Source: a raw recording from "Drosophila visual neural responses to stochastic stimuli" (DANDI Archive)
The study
The authors alter ion channel expression in single cell types of the fly motion-detection circuit and ask how the timing of excitatory and inhibitory inputs relates to the speed tuning of motion detection. Mi4 neurons are inhibitory medulla inputs to the direction-selective T4 cells.

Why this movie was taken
The collection records responses of identified neurons to visual stimuli. This is a living female control fly (Mi4_GC6f, no manipulation listed); other flies in the set carry RNAi against the calcium channel cacophony in Mi4. One panel shows two-photon fluorescence (930 nm excitation) of GCaMP6f in Mi4 neurons of the optic lobe, brighter when calcium rises. The clip covers the first 780 of 11577 raw frames, 4 averaged per frame: 195 frames, about 0.31 s apart, 0 to 59.69 s, taking the stated 13 Hz as correct (a header says 3 Hz). Which stimulus was shown, and when, is not stored. Stripes or uniform flicker are probably stray stimulus light. Frames appear already motion-corrected, so black margins and jumps can occur. Contrast is fixed; scale is unrecorded; orientation is uncertain.

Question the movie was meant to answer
Does calcium in Mi4 neurons of a control fly change during a visual stimulus session, and if so where and when?

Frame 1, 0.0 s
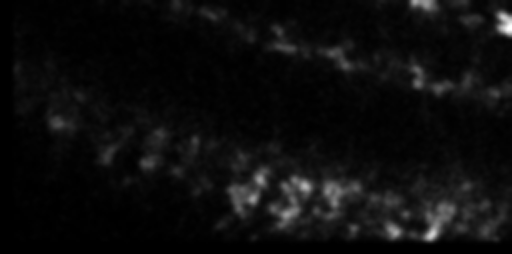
Mi4 neurons are columnar cells of the medulla, roughly one per column, so together they map visual space. From other work, each has a cell body in the medulla cortex and arbors in outer layers and in inner layers down to M10, where T4 dendrites lie. Mi4 depolarizes to brightening with slow, sustained kinetics, driven largely by L5, and releases GABA onto one flank of the T4 dendrite. That delayed inhibition, set against faster central excitation such as Mi1's, helps T4 reject motion in the wrong direction. Calcium entering through channels such as cacophony links depolarization to release, and GCaMP6f reports that rise. This control fly has its channels intact, so its Mi4 responses are the reference for the knockdown flies.

Now, the Mi4 processes form two layered bands across the neuropil: a thin, broken one, and a broader one whose clumps are probably arbors of neighbouring columns. The dim gap fits layers where Mi4 has only thin neurites, though which band contains M10 is uncertain. The brightest spots, beyond the thin band, may be cell bodies or other neurites. Some clumps outshine others, but one frame cannot separate calcium from reporter level or focus, so this is a starting point and not evidence of a response.

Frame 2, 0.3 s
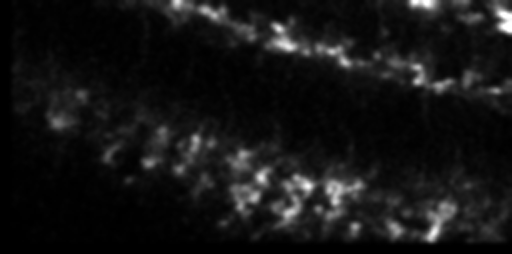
Calcium may be rising in many Mi4 neurons at once, since the thin band brightens along nearly its whole length within about 0.3 s and fills in places that were almost dark. Clumps in the middle of the broader band brighten more modestly, while its far right end stays level or fades slightly. The gap between the bands stays dark, which argues against stray light raising the whole field. GCaMP6f can rise this fast, and from other work Mi4 depolarizes to brightening, so columns gaining together could reflect light increasing over a wide part of visual space, perhaps when the display or laser scan began.

A small shift in focal plane is an equally serious explanation: the processes also look sharper, some fine spots newly resolve, and haze around the right-hand clumps thins. Calcium should decay or follow a stimulus, whereas a settled focus would persist, so this step alone does not establish a response.

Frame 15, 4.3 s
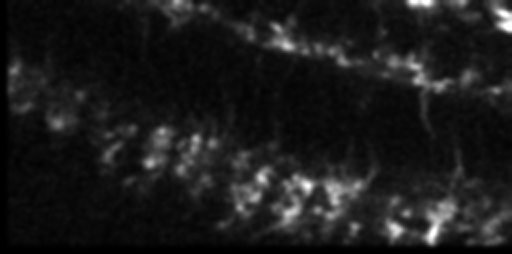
The imaging plane is probably moving through the Mi4 arbors, bringing the neurites that link the two bands into view. Near the brightest broad-band clumps, one thin process hangs from the thin band and another rises toward it. Both emerge by about 0.9 s, are clear by 1.5 s and then persist, fading mid-gap where they probably leave the plane. They fit Mi4's columnar plan, with axons joining arbors in separate layers, although no single neurite can be followed across.

Over the first 2 to 3 s, the thin band dims, especially at its far left, while several broad-band clumps hold or brighten. A decaying calcium response to the start of scanning could contribute, but newly resolved anatomy favours a focus shift, and this weakens the earlier reading of a calcium rise at 0.3 s. Arbors at the far left edge appear partly because the margin moves.

At 4.3 s the background lightens abruptly everywhere, roughly doubling in the gap, so stimulus light has probably just come on. Any Mi4 response to it should follow within a few tenths of a second.

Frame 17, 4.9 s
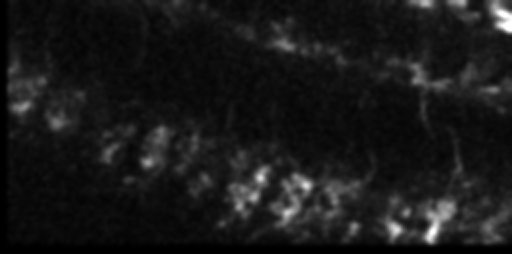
Mi4 processes in different places are changing in opposite directions just after stimulus light probably came on at 4.3 s, so this may be a visual response. The thin band holds at the first lit moment, then loses nearly half its signal by 4.9 s, keeping its bead pattern and barely shifting sideways. Falling calcium would do this at about GCaMP6f's decay speed. Two broad-band clumps dim too, one left of centre and one beside the curved neurite, while the central pair and brightest right-hand arbor hold.

The far-left arbors brighten by roughly half, with their brightest spots in the same places although the margin hardly moves, and a bead at the far right end of the thin band also brightens. Those rises suit Mi4, which depolarizes to brightening. Columns that do not face the light could instead be suppressed by it, but that is a guess.

Fine neurites above the broad band disappear as faint segments enter the gap. Dimming cells would lose their neurites from view, but new segments suggest some change of depth, so movement may share in the change.

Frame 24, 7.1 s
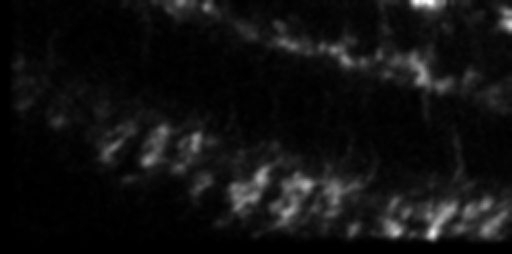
The Mi4 changes are reversing as the stimulus light goes off, about 2 s after it came on, which suggests that both follow the light. The haze halves at 6.2 s and is gone by 6.5 s. The thin band, dim throughout the lit period, begins to brighten at 6.5 s and gains along most of its length by 7.1 s. The far-left arbors, bright throughout it, sink almost to background over the same interval, and the bead at the thin band's far right end fades by about half.

The left arbors and the bead therefore behave as Mi4 should, staying bright through a sustained light and decaying within a second after it. The thin band does the opposite, rising when the light ends. That could be release from suppression in columns that do not face the light, since Mi4 itself usually depolarizes to brightening.

The brain also moves: from 6.8 s the margins shift, arbors fill in at the right end of the broad band and faint neurites reappear above it. The first changes at 6.5 s precede most of this shift, but depth cannot be checked, so movement may still contribute.

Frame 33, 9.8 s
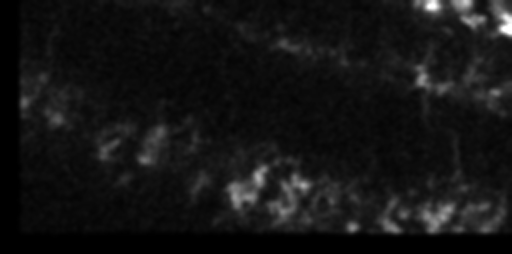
The Mi4 processes are repeating their changes as the stimulus light returns at 8.3 s, 4 s after its first onset, so these changes look tied to it. The thin band peaks at 7.4 to 7.7 s and has already lost about a third by 8.0 s, in the dark. After light onset it falls further, to about 40% of its level just before, and is lowest by 9.8 s. Its first decline therefore belongs to the end of its rebound or to movement, and the rest follows the light.

The far-left arbors double by 8.6 s and the bead at the thin band's far right end rises by about two thirds, both staying up while the light lasts. The arbors keep their pattern, which fits a sustained Mi4 response to brightening. The two main central clumps hold while the next one rightward fades.

Movement is present too. Fine neurites in the gap vanish and extra bright bodies, probably somata, appear beyond the thin band by 8.6 s. The fly may move when the light comes on, so part of the dimming could be a change of depth.

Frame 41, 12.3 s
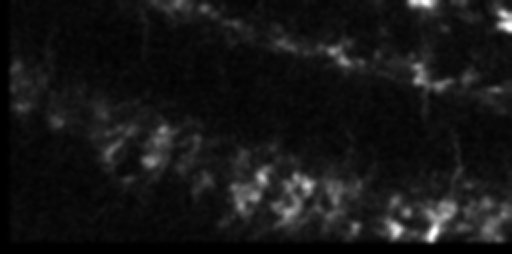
The Mi4 thin band rebounds again as the stimulus light goes off. It stays dim to 10.2 s, starts up at 10.5 s with the clearing haze, more than triples along most of its length by 10.8 s, then fades by nearly half before the next light. The light has come on at 4.3, 8.3 and 12.3 s, so it runs about 2 s on and 2 s off.

The fade begins while the gap is dark, so returning light cannot explain it. A calcium rebound after light-off, perhaps release from suppression, could rise and decay like this. The far-left arbors and the bead at the thin band's far right end again do the reverse, halving after light-off and staying low until the light returns at 12.3 s, as processes excited by light should.

Movement is strong here: the margins reach their widest around 10.8 s, fine neurites reappear and the extra somata fade. One forked thin-band segment stays bright as its neighbours fade, and right-hand arbors gain, partly as the margin recedes. Calcium and displacement therefore remain mixed.

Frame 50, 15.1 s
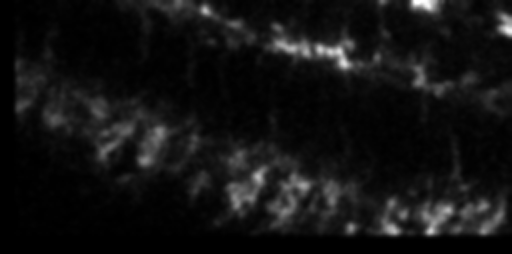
The Mi4 layer goes through another cycle locked to the light, which is on from 12.3 to about 14.3 s. The thin band sinks to less than half its earlier level by 13.2 s and stays low through 14.2 s, then brightens about sixfold by 15.1 s after the light ends. The far-left arbors double and the bead at the thin band's far right end nearly doubles within about 0.6 s of light onset, and both hold while the light lasts. That sustained rise suits Mi4, whose response to brightening hardly decays [PMC7069908].

The dimming involves little sideways shift and keeps the bead pattern, and the central pair of broad-band arbors hardly changes, so falling calcium is a good candidate. After light-off the bead fades by nearly half, but this time the far-left arbors stay bright, so they do not simply follow the light.

Tissue motion clearly takes part in the recovery. At 14.8 s the arbors smear and the margins jump; by 15.1 s the processes are sharp and fine neurites are back in the gap. The middle of the thin band gains far more than its right-hand fork, from unequal columns or a tilted plane.

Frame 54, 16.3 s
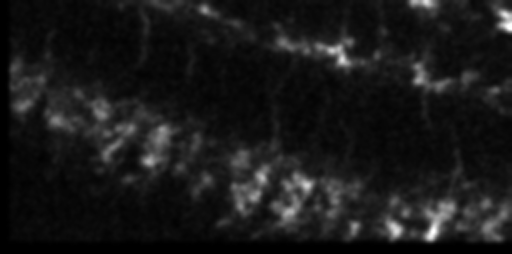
The Mi4 processes of the thin band are fading again in the dark part of the cycle, as they did from 10.8 s. The decline begins by 15.7 s, about 1.4 s after the light went off, and takes off roughly a fifth by 16.0 s, before haze returns at 16.3 s. Returning light therefore cannot start it, and a decaying calcium rebound after light-off remains possible. The dark phase lasts about 2 s, the same as the lit phase.

The loss is uneven: the left part of the band's bright middle stretch dims strongly, its right-hand corner barely, and the fork farther right holds. Columns may differ in calcium, but slow tissue drift is also evident: the margins recede, left-edge arbors fill in while it is still dark, and gap neurites sharpen. One central neurite can now be traced faintly from thin band to broad band. It fits an Mi4 axon linking its two arbors, although a junction of two cells' processes cannot be excluded.

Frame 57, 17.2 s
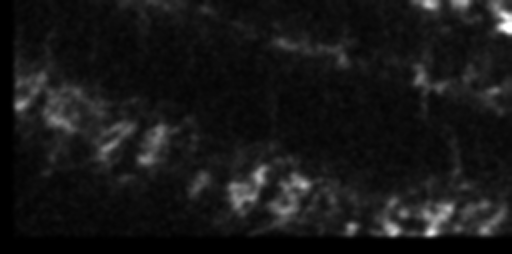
The Mi4 processes respond to the light again, which came on at 16.3 s, 4 s after the previous onset. The middle of the thin band falls to less than half by 17.2 s, while its right-hand fork dims less. The haze is as strong as in earlier lit phases throughout, so the dim state again belongs to the light. The far-left arbors rise by about 60% and the bead at the thin band's far right end by about 70%, so opposite changes in different Mi4 processes now recur for the fourth time.

Falling calcium could produce the band's decline, since its pattern is kept, but the imaging plane is probably also changing depth. The central neurite and others in the gap fade, as do an arbor left of the elongated clumps and the tufts flanking the central pair. The central pair keeps its brightness with crisper outlines, a ring-like arbor brightens at left, and another bright body, probably a soma, enters beyond the thin band. The soma points to movement; the ring-like arbor could equally be a left-hand column responding to the light.

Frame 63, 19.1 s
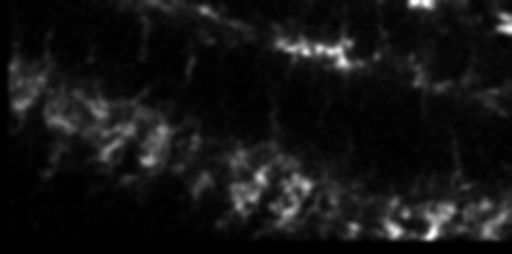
The Mi4 thin band is recovering for the fourth time as the light goes off, near 18.3 s. Its middle stays low until 18.2 s, starts to rise at 18.5 s as the haze clears, and nearly doubles again by 18.8 s. Earlier recoveries came about 4 s apart, and so does this one, each within about 0.3 s of the haze clearing, which ties the rise to the end of the light.

A calcium rebound after light-off could rise this fast, and the central pair of arbors holds throughout. The bead at the thin band's far right end does the opposite: it stays bright to 18.5 s and then halves by 19.1 s, as an Mi4 process excited by light should. The left-edge arbors lose only a little.

The imaging plane has probably changed depth as well: the thin band resolves into beads, the central and left-hand neurites return to the gap, and probable somata that brightened late in the lit phase disappear. The right-hand fork fades early and recovers little. Motion therefore differs between cycles while the band and the bead repeat, which favours calcium.

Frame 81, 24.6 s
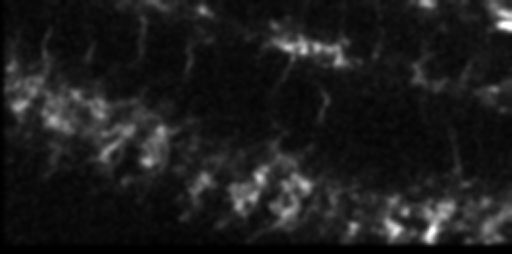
Mi4 fluorescence follows the light through another cycle, and this time the tissue is nearly still, so calcium is the likelier cause. The light is on from 20.3 to about 22.3 s. The bead at the thin band's far right end doubles within 0.6 s, stays up for the whole lit period and returns to its dark level by 23.7 s. Probable somata do not change and the margins hardly move. A sustained rise and a decay of about a second fit an Mi4 response to brightening, reported by GCaMP6f.

The thin band's middle falls by about 40% by 21.2 s, begins to recover while the light is still on, jumps by 22.8 s after light-off, then fades in the dark. It keeps its beaded outline and the central neurite stays faintly traceable, so the same processes are in view and falling calcium is plausible there too. This dip is milder than before, perhaps through adaptation.

The central pair barely follows the light, although that neurite appears to join them to the band. The arbor just left of the pair strengthens in the light. By 24.6 s, as the next light begins, the bead has doubled again and the neurite's lower stretch fades.

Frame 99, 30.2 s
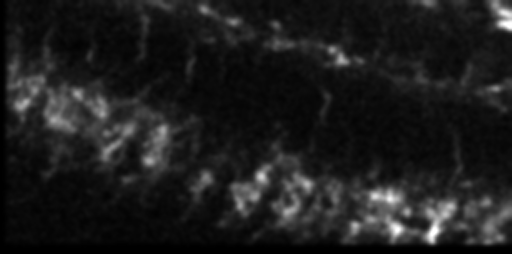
The bead at the far right end of the thin band keeps answering the light, while the imaging plane probably settles at a new depth in the right half of the medulla. The bead stays bright to the end of the light near 26.3 s, falls by about half by 28.0 s and rises again from 28.6 s when the light returns, so this Mi4 process responds in every cycle.

Between 25.5 and 26.5 s, two bright clumps appear in the broad band to the right of the central pair, soon joined by a faint short neurite above them. They start to strengthen in the light, jump as it ends, and persist to 30.2 s through the next light. Calcium in one column is possible, but arriving together with a neurite suits exposed anatomy better.

The thin band now departs from its cycle: it gains nothing when the light ends at 26.3 s, then loses its left part by 28.3 s and more as the arbors smear at 28.6 s. The central neurite vanishes, and by 30.2 s new beads extend the band leftward. The band's earlier rebounds were therefore not an obligatory result of light-off. The central pair still holds nearly steady.

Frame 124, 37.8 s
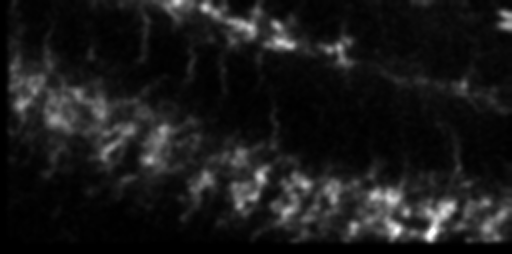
The light goes off near 30.3 s and does not return, and the imaging plane then probably drifts slowly through the medulla, exchanging one set of Mi4 processes for another over several seconds. The bead at the thin band's far right end falls to half within about 1.5 s of light-off and then stays low, as a process driven by the light should.

The curved neurite in the right half of the gap fades from 31.4 s and is lost by 35.4 s. The missing central neurite reappears faintly at 36.6 s and by 37.8 s runs in two segments from thin band to broad band, while a tuft fills in at its lower end. The thin band's right-hand fork dims, then returns in a different shape, so other processes have probably replaced those seen before.

The thin band recovers in sequence: its left stretch by 32.6 s, its middle only from about 35.4 s, its fork last. A tilted plane sweeping the layer would do this. Most broad-band arbors stay steady, though the clump right of the central pair gains toward 37.5 s. The roughly 4 s cycle has stopped with the light, so the band's rise here cannot be a simple response to it.

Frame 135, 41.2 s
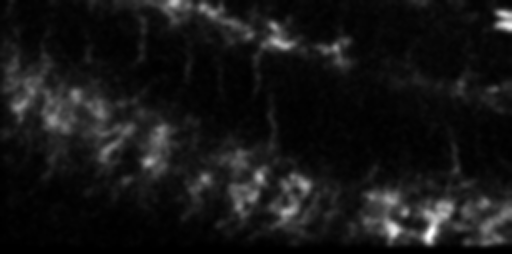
One Mi4 arbor in the broad band is probably leaving the imaging plane as the medulla keeps drifting slowly. The clump just right of the ring-shaped arbor weakens gradually from 37.8 s, breaks into faint strands by about 40 s and is almost gone at 41.2 s. The ring-shaped arbor itself keeps its brightness, while the bright clumps on the other side, which came into view near 26 s, lose about a third over the same time. Falling calcium could look like this, but a decline of about 3 s is slow for GCaMP6f, so calcium itself would have to fall slowly, as a sustained Mi4 response might allow.

The neurites favour drift. The upper stretch of the central neurite strengthens and nearly meets its lower stretch, which supports an Mi4 axon joining the two layers, while two neurites to its left and the thin band's far-right strand fade.

The gap stays dark throughout, now nearly 11 s after the last light, and the far-right bead that followed every flash stays at its dark level. No visual response is evident here.

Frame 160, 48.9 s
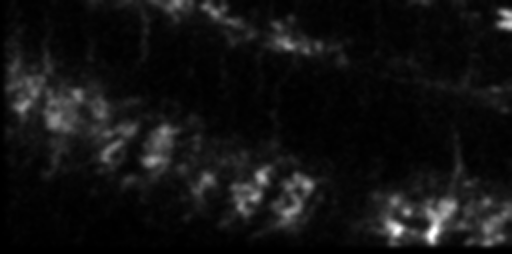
The Mi4 processes are probably still being carried in and out of the imaging plane by small tissue movements. At 41.5 to 42.2 s, with the gap still dark, the bead at the thin band's far right end doubles and probable somata beyond the band appear for a frame or two, while the band's middle does not change. Spontaneous calcium is possible, but somata arriving at the same time suit movement, so even the bead that followed the light can brighten without it.

The bright clumps to the right of the central pair, which appeared near 26.5 s, lose about 40% between 44.3 and 46.5 s and stay dim. The right-hand fork of the thin band is bright at 43.1 to 44.3 s and fades by 46.5 s. The tuft below the central neurite does roughly the reverse, weakening at 43.7 s, returning by 46.5 to 47.7 s and vanishing by 48.9 s. One calcium change shared by the whole layer would not put neighbours out of step like this.

By 48.9 s the thin band's middle and the upper central neurite dim together, while the central pair stays bright and crisp, so a depth shift fits better than GCaMP6f decay. At 44.9 and 48.9 s a second faint process slopes from the thin band toward the lower neurite, so the lower stretch may belong to another cell.

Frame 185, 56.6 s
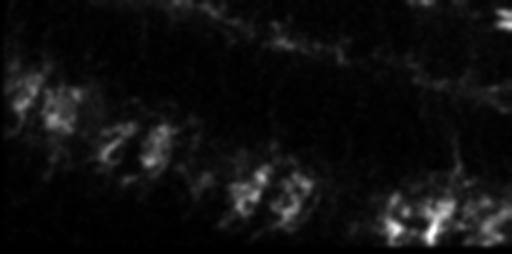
The medulla is probably drifting slowly in depth again, so some Mi4 processes leave the imaging plane while others enter. The left and middle parts of the thin band fade gradually from 48.9 to 55.4 s, and the fine neurites descending from its left part fade away over the first few seconds. In the broad band, the small arbor left of the central pair weakens, and the lobe beside the second arbor from the left is nearly gone by 56.6 s. Meanwhile a strand fills in between the thin band's middle and its far-right end, clearest at 56.6 s.

This slow loss is far longer than GCaMP6f's own decay, so calcium itself would have to fall over seconds. Bleaching or one shared fall in calcium would not spare the elongated clumps and right-hand arbors while the strand gains. Bright bodies, probably somata, briefly enter beyond the thin band at 52.9 s, which also fits movement. The gap stays dark, and no visual response is evident.

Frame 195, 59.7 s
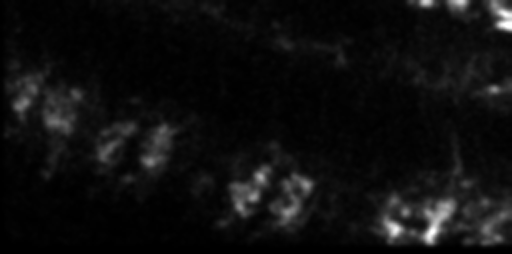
The medulla probably drifts slowly and then shifts abruptly in depth, changing which Mi4 processes lie in the imaging plane. The left part of the thin band and the small arbor left of the central pair weaken gradually to 59.1 s. Between 59.1 and 59.7 s the change is sudden: bright bodies, probably somata, enter beyond the thin band, the lower branch of its far-right fork fades, and the strand leading to that fork gives way to faint processes running across the layer. The bead at the far right, which earlier followed the light, nearly doubles. Calcium could explain the bead alone, but not the exchange of anatomy around it.

The central pair and right-hand arbors largely hold, and the gap stays dark, so nothing indicates renewed stimulus light. This last change warns that movement can imitate part of the lit state.

Over this minute, then, Mi4 signal does change, and for the first 30 s it follows a light that was on for 2 s and off for 2 s, seven times. The far-right bead brightened with every flash, the far-left arbors clearly with the early ones, and the thin band dimmed with the first five. Sustained rises in the light are what Mi4 should show, so a calcium response is probable, although movement in depth was not measured.

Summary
Mi4 neurons are columnar medulla cells. From other work, they depolarize to brightening [PMC8891015] and hold that response with little decay [PMC7069908]; calcium enters and they release GABA onto T4 dendrites, giving slow inhibition that helps T4 reject motion in the wrong direction. Here, Mi4 processes form a thin band and a broader band of clumped, probably columnar arbors, joined by fine neurites. A uniform haze, probably stimulus light, came on seven times, 2 s on and 2 s off, from 4.3 to about 30.3 s. A bead at the thin band's far right end brightened with every light, by about 30 to 100%, and fell by roughly half after it. Arbors at the far left edge brightened clearly with the first five lights. The thin band did the opposite, sinking to about 35–40% of its prior level in the first four lights and 60% in the fifth, and rising after each of these, before it stopped following. The central pair of broad-band arbors held nearly steady. The brain also moved: fine neurites and probable somata came and went, and after the light stopped, slow drift carried arbors in and out, with many neurites in view at 37.8 s and few at 59.7 s.

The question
Mi4 fluorescence does change with the stimulus light, and a calcium response is probable but not proven. The best case is the far-right bead: it rises within about 0.6 s, stays up for the whole light and decays in about a second, including at 20.3–22.3 s and 24.3–26.3 s, when the tissue was nearly still and the somata did not change. The far-left arbors doubled with the second and third lights while keeping their pattern. The thin band's dimming also kept its pattern at light onset and came with no consistent sideways shift, so falling calcium is plausible there too. Against this, somata entered during some lights, the left arbors did not always fall after light-off, the band rebounded amid clear motion, and bead and somata brightened together without light near 42, 53 and 59.7 s. Movement in depth locked to the light could therefore mimic part of the response. What the light showed and a calcium-independent marker are missing.

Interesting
1. Mi4 processes a short distance apart changed in opposite directions with the same light. Columns facing the light may be excited while others are suppressed by it, which would sharpen the inhibition reaching T4. Confidence is low to moderate. Small flashes at known positions, imaged with GCaMP6f and a calcium-insensitive red marker, would test it.

2. The thin band's dimming shrank by the fifth light and was gone or slight by the sixth, while the bead's rise did not shrink. The suppressive part may adapt faster than the excitatory part, or the fly may have stopped moving. Confidence is low. Repeated flashes with longer rests and a red marker would separate these.

3. The central broad-band arbors stay steady while the thin band varies. Mi4 may handle calcium differently in its outer and inner arbors, which would matter for GABA release onto T4. Confidence is low, since a tilted, moving plane could do the same. Fast volume imaging of single labelled Mi4 cells would separate these, and cacophony knockdown would show whether that channel contributes.

